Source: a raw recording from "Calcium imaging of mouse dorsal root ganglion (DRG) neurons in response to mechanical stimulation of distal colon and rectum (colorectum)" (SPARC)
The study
The authors recorded sensory neurons in DRGs from T12 to S1, in ex vivo preparations still connected to the distal colon and rectum (colorectum), to characterize responses to mechanical and chemical stimuli applied to the colorectum and to map where the responding neurons lie.

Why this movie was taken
It is one recording of many, not chosen for what it shows, so it may be uneventful. It shows the L2 ganglion of mouse 20200924 (saline group; sex and age not given). VGLUT2 sensory neurons express GCaMP6f (brighter when calcium rises); widefield. The file name gives the stimulus as graded colorectal distension, steps from 15 to 60 mmHg; onset times are not recorded. Only a small share of a ganglion's neurons serve the colon. Left: fluorescence as deposited, reduced in size. Right: same field, aligned, each spot's rise over baseline relative to its surroundings (black none, white 5%), lightly smoothed in space and time; it hides field-wide changes, and focus shifts, movement or debris can light it up. Rings or crescents there when tissue shifts are probably dust. 175 frames, one in 7 of 1225, so brief events can be missed. No time stamps (complete recordings last about 30 to 35 s); scale not recorded.

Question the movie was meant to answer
Do any neurons in this ganglion change their calcium signal during colorectal distension, and if so, which, when and where?

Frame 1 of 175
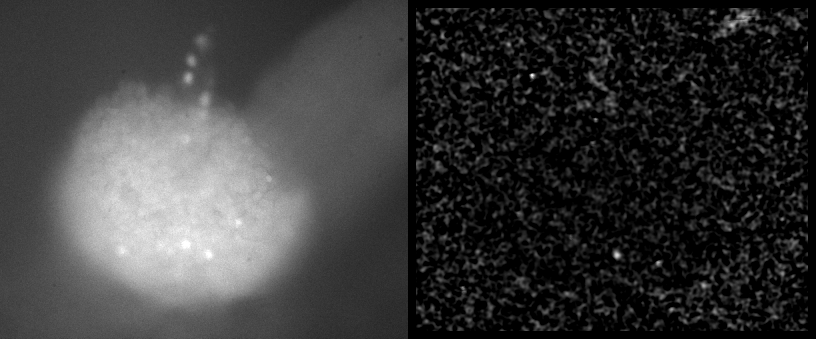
This is an L2 dorsal root ganglion, a rounded cluster of sensory cell bodies, with a fainter band beside it that is probably nerve or root. Each neuron sends one axon branch to peripheral tissue and one to the spinal cord. In colonic afferents, stretch of the gut wall opens mechanically gated channels at the endings. Spikes travel along the axon past the ganglion and can invade the soma, where voltage-gated channels admit calcium and GCaMP6f brightens. Graded distension asks which neurons do this and at what pressure; at L2, probably only a few serve the colon.

At the start the ganglion looks mostly quiet. Its diffuse glow is resting GCaMP6f fluorescence summed from many VGLUT2 neurons at different depths, so single somata blur together. A few compact somata stand out near the margin farthest from the faint band, and a short file of bright bodies, perhaps displaced neurons, extends beyond the opposite edge. High brightness alone may mean more indicator, raised resting calcium or poor health, not firing. One of the bright marginal somata already sits slightly above its baseline in the change map, which could be ongoing activity, decay from an earlier transient, or slight movement. No response can be tied to distension yet.

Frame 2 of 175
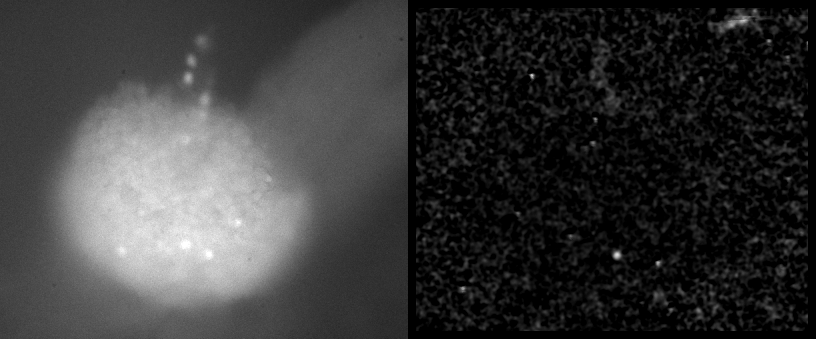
The ganglion remains mostly quiet, and the one candidate from the start is still there. The right-hand soma of the bright marginal pair stays slightly above its baseline as a compact, round spot, while its brighter neighbour shows no matching rise. That contrast makes a shift of the whole ganglion a less likely cause and favours raised calcium in this one neuron, though a small local focus change could still do it.

If the recording has the usual length, only about 0.2 s has passed. GCaMP6f signals in somata commonly outlast that, so persistence cannot separate continued spiking from the slow tail of an earlier burst, and the signal cannot be tied to distension. Several other pinpoints, including those outside the ganglion, lie beside dark specks and are probably dust offset by tissue alignment. The diffuse patch at the far edge of the nerve or root is not cell-shaped, so it probably reflects movement. No new neuron is convincingly recruited.

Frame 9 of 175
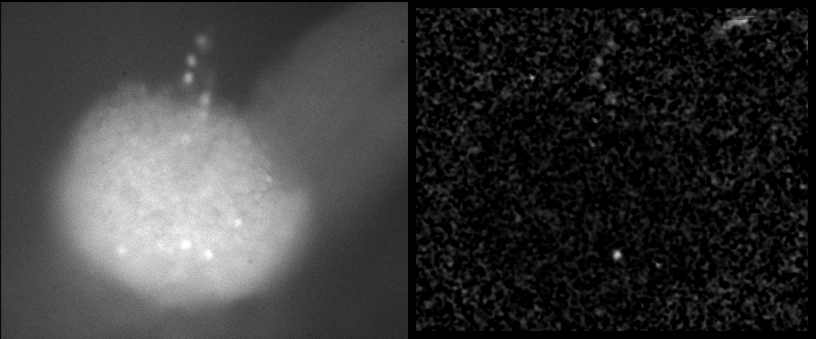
The same marginal neuron keeps its calcium slightly above baseline, and no other neuron joins it. Its soma remains a compact spot of nearly steady strength for what is probably about 1.4 s, while the brighter neighbour still shows no matching rise. The dust-like pinpoints weaken as the tissue position changes slightly, yet this spot stays on the soma, which strengthens the case for a cellular signal.

Such a plateau does not fit well with a few spikes fired before the recording, since GCaMP6f in these somata usually returns to baseline within 1 to 2 s (PMC6513768). Continued firing, or slow calcium clearance after a larger burst, would fit better. A steady focus offset remains possible, and the neuron may simply start high compared with its level later in the recording.

The tissue shift in the last two frames may mark the first pressure step tugging on the attached nerves: another recording of this ganglion, and an L5 ganglion of another mouse, move at nearly the same moment of their distension runs, whereas a recording with flow along the colon lining shows no such step. The neuron was already raised before the shift, so its signal is better read as ongoing than as a response. The faint patches around the file of bodies outside the ganglion flicker and are probably movement.

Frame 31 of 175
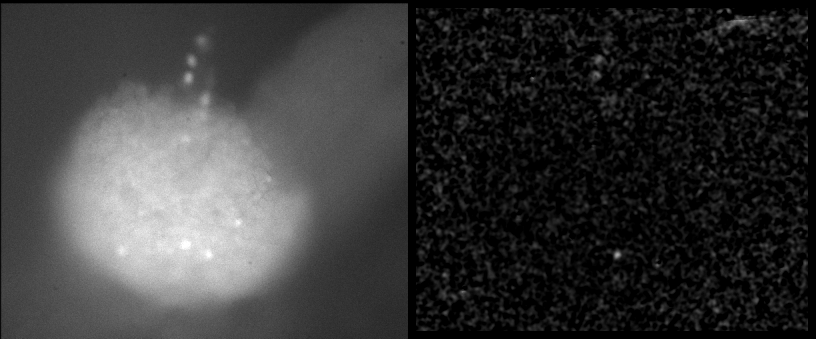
The same marginal neuron holds its calcium above baseline for what is probably another 4 s, but the level is slowly running down, and the rest of the ganglion stays quiet. Its soma remains a compact spot throughout and ends about a fifth weaker than it began, with no step in the decline, while the brighter neighbour stays flat.

This duration makes the tail of a brief burst unlikely, because GCaMP6f would have faded by now. Steady low-rate firing that is gradually slowing could produce such a level; so could slow calcium recovery in a stressed cell. Slow bleaching could also make a soma start high, but the brighter neighbour shows no matching excess, so bleaching alone is a weaker explanation unless this soma carries a different, more easily bleached fluorescence.

The tissue stays displaced through the whole interval, as would happen if the first and lowest pressure step, nominally 15 mmHg, were being held. No neuron shows the abrupt rise expected if that step had recruited it, and the marginal neuron's level does not follow it. The bodies outside the ganglion and the nerve or root edge only flicker, probably from movement.

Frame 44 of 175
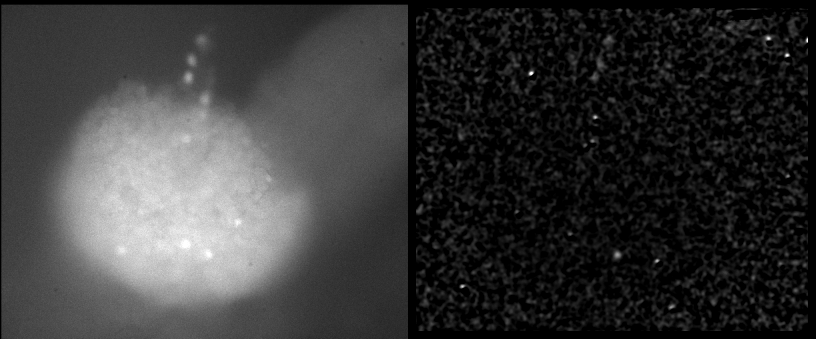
A neuron near the middle of the ganglion may take up a little calcium for about a second, while the marginal neuron continues its slow decline. Early in the interval, just after the tissue slides back, a faint soma-sized patch swells to about 1% and is gone again before the tissue moves the other way. The patch rises and fades while the tissue lies still, so displacement alone does not explain it, but a small focus change during the shift could, and one weak event is not proof of firing.

If the slide back marks release of the first pressure step, as its agreement with other distension recordings suggests, this neuron brightened in the pause rather than during the distension. That would not suit a simple stretch-sensitive colonic afferent; recoil or contraction of the gut wall after release, or spontaneous firing, could do it.

The marginal soma loses contrast gradually, with no abrupt step at either shift, so its level does not follow the probable pressure change. Late in the interval the tissue moves further than it did before, probably the start of a second, higher step. Sharp pinpoints then stand out together across the ganglion, the nerve or root and the empty surroundings. Most sit beside dark specks and are much smaller than a soma, so they report tissue sliding past fixed dust, not synchronous firing.

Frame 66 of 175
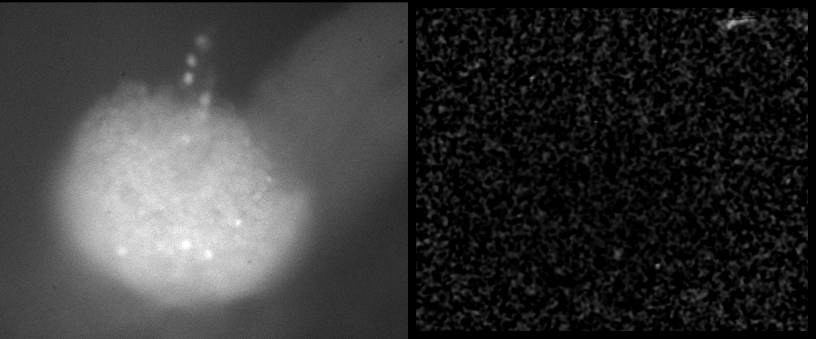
The marginal neuron's calcium sinks a little further over what is probably about 4 s, but it stays above baseline, and no other neuron takes up activity. Its soma fades unevenly, with small flickers, to a weak spot that keeps roughly two thirds of its starting excess. A slow fall with no fresh transient fits declining spontaneous firing or gradual calcium clearance; bleaching could add to it. The neuron's early signal now looks like a high starting level running down, which makes a pressure-evoked response less likely.

The tissue stays displaced, with its dust pinpoints lit, for most of the interval and then slides back as a streak lights up at the far edge of the nerve or root. This hold and release last about as long as one 5 s pressure step in published recordings of this preparation (PMC6513768), so it is probably the second step, nominally 30 mmHg. No soma in this focal plane is visibly recruited while it is held. The mid-ganglion spot that had brightened before this step now lies at its lowest level, so if it is a neuron, this distension did not excite it. The marginal soma was weakening before the slide back, so movement alone does not explain its decline.

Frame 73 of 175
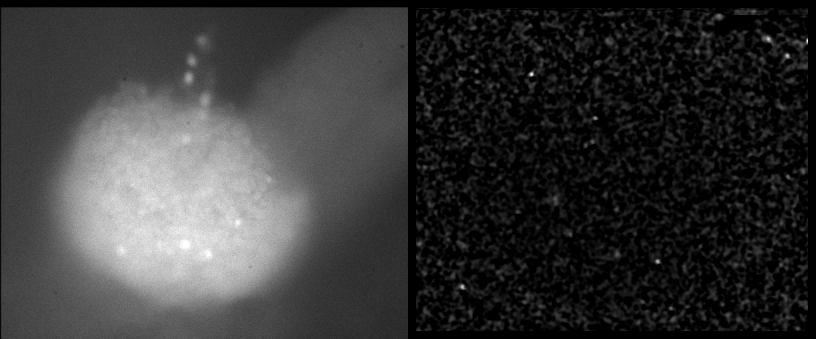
The mid-ganglion neuron is probably taking up calcium again, while the marginal neuron continues its slow decline without reaching baseline. Over what is probably about 1.3 s a faint patch the size of a soma emerges near the middle of the ganglion and gains roughly 1 to 1.5%. It lies where a similar patch swelled briefly in the preceding pause, so random texture is now unlikely. A deeper neuron, blurred by lying below the focal plane, would look like this.

The patch grows while the tissue lies still in its returned position and before the fresh shift at the end, so neither movement nor the next probable pressure step readily explains the rise. It again begins just after the tissue has slid back. Recoil or contraction of the colon after release could excite such a neuron, but spontaneous firing could coincide by chance, and a slow focus drift is not excluded.

The marginal soma is dimmer but keeps more than half of its starting excess and shows no rebound, so earlier firing or a raised calcium level is still subsiding. The sharp pinpoints that return together at the end, inside and outside the ganglion, coincide with the fresh tissue shift and are again probably dust.

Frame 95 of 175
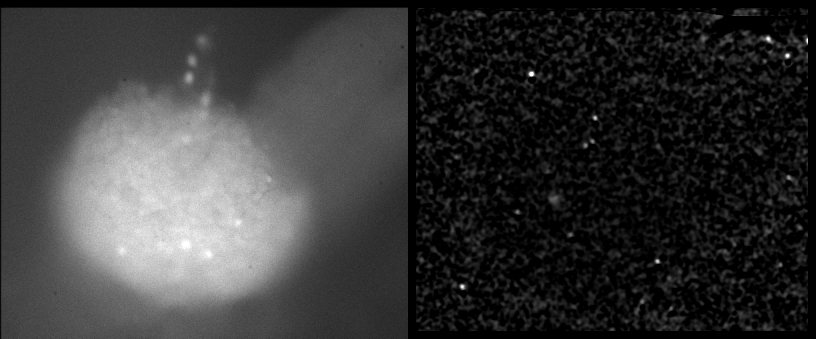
A neuron near the middle of the ganglion keeps a little calcium above its quiet level, while the marginal neuron continues to run down. The faint, soma-sized patch sinks almost into the texture for a short time, returns less than halfway through, and then holds at the same place as a slightly stronger, blurred spot for what is probably the last 2.5 s. Its return makes random texture less likely, and its soft edge would suit a soma below the focal plane.

The sharp pinpoints beside dust stay lit even while the patch is weakest, so the displacement that reveals them does not by itself explain it; a small focus change still could. If neuronal, the slow, low rise fits sparse firing building up GCaMP6f signal better than an abrupt burst.

The tissue has stayed displaced, further than in the earlier shifts, so a third and higher pressure step, nominally 45 mmHg, is probably being held. An afferent near its threshold could fire sparsely here, but the neuron began to brighten before this step and then dipped soon after it started, which is not a clean response to pressure. With one weak candidate, spontaneous activity remains as likely. The marginal soma keeps about half of its starting excess.

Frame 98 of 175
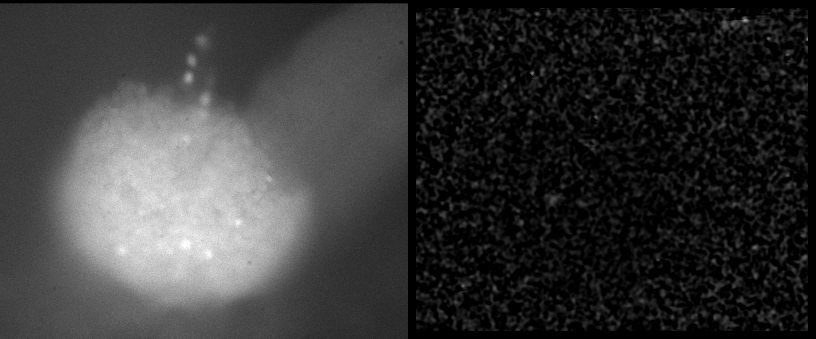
The mid-ganglion neuron, if it is one, loses some of its small calcium signal but does not go fully silent, and no other neuron is recruited. Its blurred, soma-sized patch holds for most of what is probably about 0.6 s, then dims at the end to a trace only just above the texture. The marginal neuron is weaker again but still slightly above baseline.

The dimming coincides with a shift of the tissue back toward its earlier position, probably release of the third pressure step, when the sharp pinpoints inside and outside the ganglion nearly vanish together. Their joint loss again marks them as dust. The patch outlasts most of them, so it is probably not the same artefact, but a linked focus change could have strengthened it before and weakened it now.

GCaMP6f can also lose this much in half a second if firing pauses, as it might when stretch is removed, so the two explanations cannot be separated. A fall on release would suit a stretch-sensitive afferent, but the earlier releases were followed by brightening, not dimming. No consistent response to distension is shown.

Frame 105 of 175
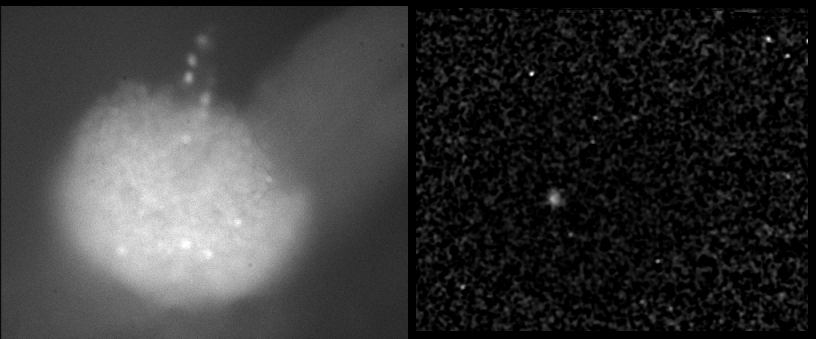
The mid-ganglion neuron now takes up calcium clearly, making it the first convincing activation in this recording. Its soma-sized patch is faint at first, then brightens over what is probably about 1 s, gains roughly 2%, and ends above any level it reached before. Almost all of this rise comes while the tissue lies still in its returned position and the dust pinpoints are faint; they light up together only at the end, after the soma is already bright. This order separates the signal from that tissue shift, so the earlier doubt about a linked focus change now carries less weight.

Such a rise fits a train of spikes invading the soma and opening voltage-gated calcium channels. Its small size is probably diluted by glow from other neurons at different depths.

If the shift at the end is the start of a new pressure step, the neuron began to fire about half a second or more before it, during the pause. That argues against this step having recruited it. Spontaneous bursting, or a response to recoil or contraction of the gut after the previous release, fits the order better. No other neuron joins it, and the marginal neuron stays low with no fresh rise.

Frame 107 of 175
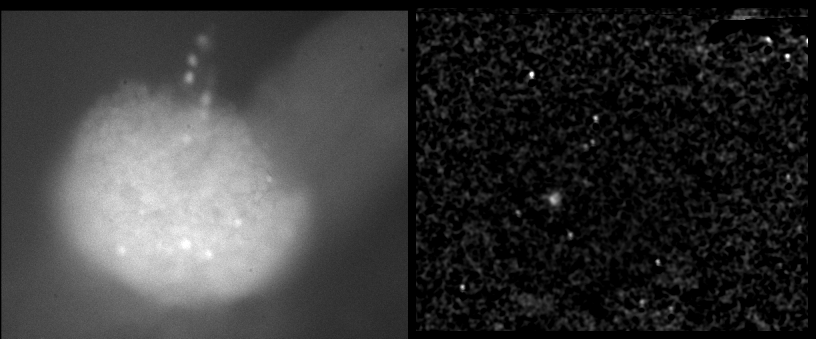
The mid-ganglion neuron keeps its calcium raised for what is probably another 0.4 s, neither climbing much further nor decaying, and no other neuron joins it. Its soma stays a compact spot of similar strength while the tissue completes its largest shift so far and the small dust pinpoints, inside and outside the ganglion, brighten together. Because the neuron does not follow them, its signal is unlikely to come from this shift.

A hold this short fits continued firing, but GCaMP6f clears slowly enough that a burst that has just ended could look much the same. The faint, broad patches appearing near the margin farthest from the nerve or root are not soma-shaped and arrive with the shift, so they are probably movement too.

The displacement has grown with each successive shift, as rising pressure would do by pulling on the attached nerves, so this is probably the fourth and highest step, nominally 60 mmHg. The neuron was already active when it began and shows no extra jump at its onset, so the step may be helping to sustain the firing but did not start it.

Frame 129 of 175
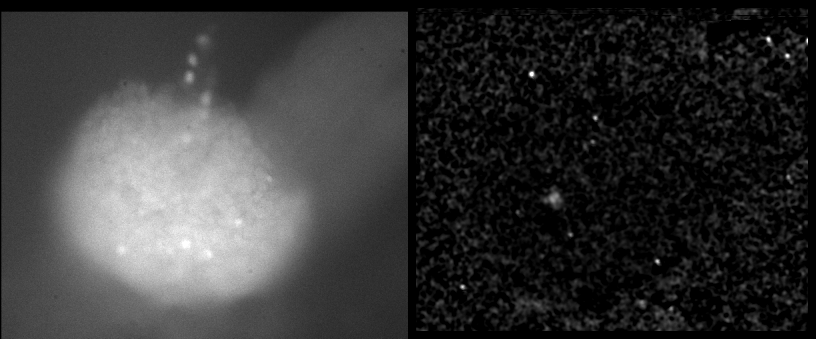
The mid-ganglion neuron sustains its raised calcium for what is probably about 4 s and then begins to lose it, and no other neuron is convincingly recruited. Its soma stays a compact spot in the same place, climbs a little to its peak around the middle of the interval, and over roughly the last second falls by about a quarter. GCaMP6f in these somata usually recovers within 1 to 2 s (PMC6513768), so the plateau needs firing that keeps renewing calcium entry, or unusually slow clearance.

The tissue stays displaced throughout, so the fourth, highest pressure step is probably being held. Slowly adapting colonic afferents fire throughout a held distension, and adaptation could explain the late fall, but so could a spontaneous bout running its course. Because the decline starts while the tissue is still displaced, return movement cannot have caused it, and a held focus offset is less likely to have made the plateau.

The broad patches at the margin farthest from the nerve or root strengthen and then fade without resolving into somata, probably from movement. The marginal neuron is now close to baseline.

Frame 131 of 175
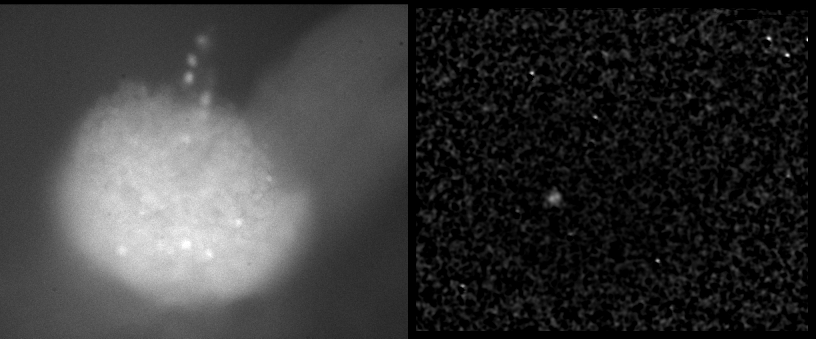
The mid-ganglion neuron keeps most of its raised calcium for what is probably another 0.4 s, losing a little more, and no other neuron joins it. Its soma stays a compact spot while the tissue slides most of the way back toward its earlier position. Over the same frames most of the dust pinpoints, inside and outside the ganglion, dim together, and the broad patches at the margin farthest from the nerve or root fade into the texture.

This separation weakens the idea of a held focus offset, because a signal made by that displacement should have shrunk with it. The fading of the broad patches also supports movement as their cause. Firing that keeps renewing calcium entry remains the better explanation for the soma, with slow clearance still possible.

The slide back probably marks release of the fourth pressure step. The neuron's slow decline began before it and does not steepen with it, so its calcium is not visibly following colonic pressure.

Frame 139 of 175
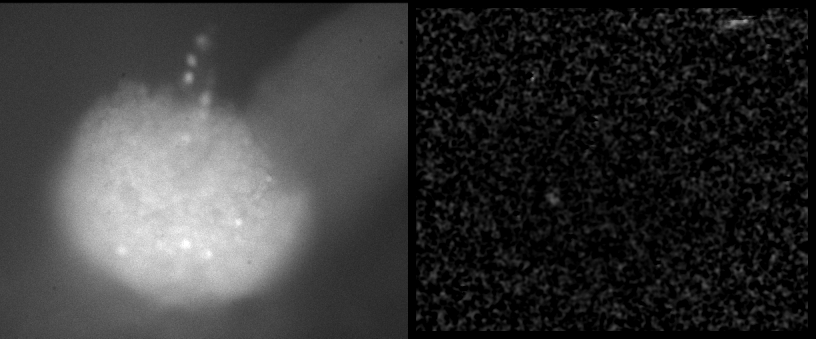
The mid-ganglion neuron goes on losing its raised calcium, and no other neuron is recruited. Its soma dims gradually over what is probably about 1.5 s, by a little less than half, to a faint spot that is still above the surrounding texture. The fall continues the one that began before the tissue slid back and is slower than GCaMP6f recovery after a burst, so firing is probably tapering off rather than stopping at once; slow calcium clearance could also contribute.

The tissue has nearly finished returning: the dust pinpoints nearly vanish early, and the streak at the far edge of the nerve or root strengthens. The soma goes on fading after the position has settled, which favours calcium decay over a movement artefact. If the colon is now deflated, loss of stretch could be removing some of the neuron's drive, but a decline already under way during the held step fits adaptation or the end of a spontaneous bout equally well.

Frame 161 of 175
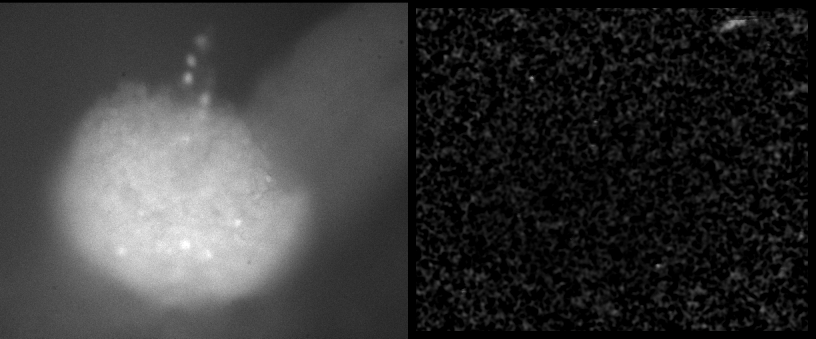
The mid-ganglion neuron returns to about baseline and stays there, ending a bout of raised calcium that probably lasted about 9 s, and no other neuron is recruited. Its faint spot sinks to a trace over what is probably the first 1.5 to 2 s, is lost in the texture, and does not rebound over the next 2 to 3 s. The whole fall, from the late plateau to here, took nearly 5 s. Published recovery of GCaMP6f in these somata is 1 to 2 s (PMC6513768), so firing probably tapered off gradually, or this neuron clears calcium slowly; an abrupt stop is unlikely.

The tissue lies nearly still during the loss, so movement did not cause it. No further tissue displacement like the earlier ones appears, which fits a colon left at rest after the highest step. The neuron's silence without stretch is compatible with a colonic afferent, but its fall was already in progress before release, and a spontaneous bout ending would look the same.

The pinpoint that flickers near the ganglion margin lies on a dark speck and is probably dust, and the streak along the nerve or root still suggests movement.

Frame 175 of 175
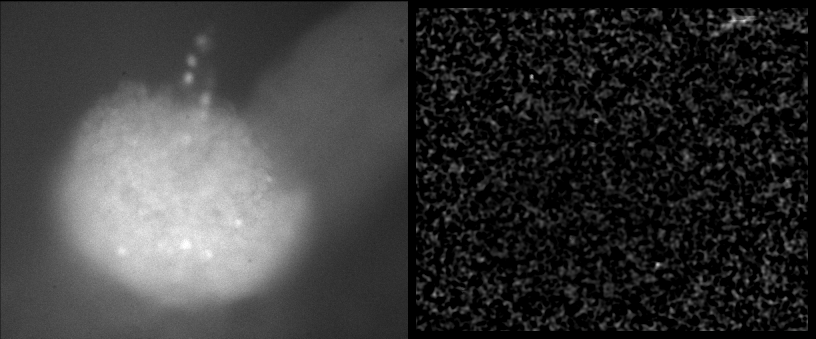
The ganglion ends the recording quiet: over what is probably the last 2.5 to 3 s, both the mid-ganglion and marginal neurons stay at baseline, and no other soma takes up calcium. The coarser texture in the last frame also covers the empty surroundings, so it is probably noise, less smoothed at the end of the recording, rather than widespread firing. The pinpoint beside a dark speck near the ganglion margin and the streak at the nerve or root edge persist, still fitting dust and movement.

Overall, one mid-ganglion neuron showed the only convincing rise, while the marginal neuron merely ran down from a high start through most of the recording. The tissue was displaced four times, each time further, for about the length of a published pressure step, so the four shifts probably mark the four distensions. Against them, the neuron brightened in each of the three pauses, started its main bout before the highest step, and began to fade before that step ended. That timing is not what a pressure-following afferent would give. Spontaneous firing, or a response to gut recoil or contraction between steps, fits at least as well, and recruitment by distension remains unproven. Such sparse activity would suit a ganglion where few neurons serve the colon.

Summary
Sensory neurons in this L2 ganglion send one axon branch to peripheral tissue and one to the spinal cord. In colonic afferents, wall stretch triggers spikes that can invade the soma, where calcium enters and GCaMP6f brightens.

The ganglion was displaced four times, progressively further, in about frames 9–31, 40–64, 73–97 and 105–129. Another recording of this ganglion and an L5 ganglion of another mouse move at nearly the same frames during distension, an S1 recording shows the same rhythm, and a recording with flow along the colon lining shows no such staircase. The four shifts therefore probably mark the four pressure steps (15, 30, 45 and 60 mmHg for 5 s each in the published protocol, PMC6513768). That puts the recording near 35 s, or 0.2 s per frame.

Most neurons stayed at resting fluorescence. One bright neuron near the margin farthest from the nerve or root began about 3% high and ran down almost steadily, reaching baseline only near frame 140. A blurred, probably deeper mid-ganglion neuron swelled briefly by about 1% (frames 33–38), rose weakly again from frame 66, then brightened clearly in frames 101–105. It held about 3 to 4%, faded from about frame 124 and was at baseline by about frame 148.

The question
One mid-ganglion neuron probably changed its calcium: it was a trace at frame 98, raised by frame 105, highest in about frames 111–123, and absent at frame 175. The marginal neuron only declined, regardless of the shifts, which does not look like recruitment. No other soma in this focal plane responded convincingly, although brief or very small events, or a rise shared across the ganglion, could be missed.

The movie does not show that distension caused the bout. Judged against the shifts, the neuron rose in the three pauses between steps, its main rise began before the fourth step, and its fall began before that step ended. It did not brighten during the second step. The neuron is therefore not a simple pressure-following afferent, but a delayed or indirect effect of distension is not excluded, because the pressure itself was not recorded.

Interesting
1. The mid-ganglion neuron brightened after each of the first three probable releases, but not after the fourth. It could sense recoil or contraction of the gut wall between steps, or fire spontaneously with a chance coincidence; a focus change is less likely because the rises developed while the tissue lay still. Confidence that it was active is moderate to high, in a link to release low. Repeated steps with varied pauses, a pressure trace and a tracer from the colon would test this.

2. The bright marginal neuron lost its signal over most of the recording while its brighter neighbour stayed flat, and the same soma also runs down, more weakly, in another recording of this ganglion. Light-driven bleaching of an unusual fluorescence, calcium recovery in a stressed cell, or subsiding firing could explain it. Confidence in the decline is high, in its cause low. Varying the light without distension, with sodium-channel block and a calcium-insensitive dye, would separate these.

3. The ganglion's own displacement may serve as a built-in record of the stimulus, since inflation probably tugs it through its nerves. Confidence is high that the shifts follow the distension program, low for the exact pressure at each. Synchronized pressure recording would calibrate it.

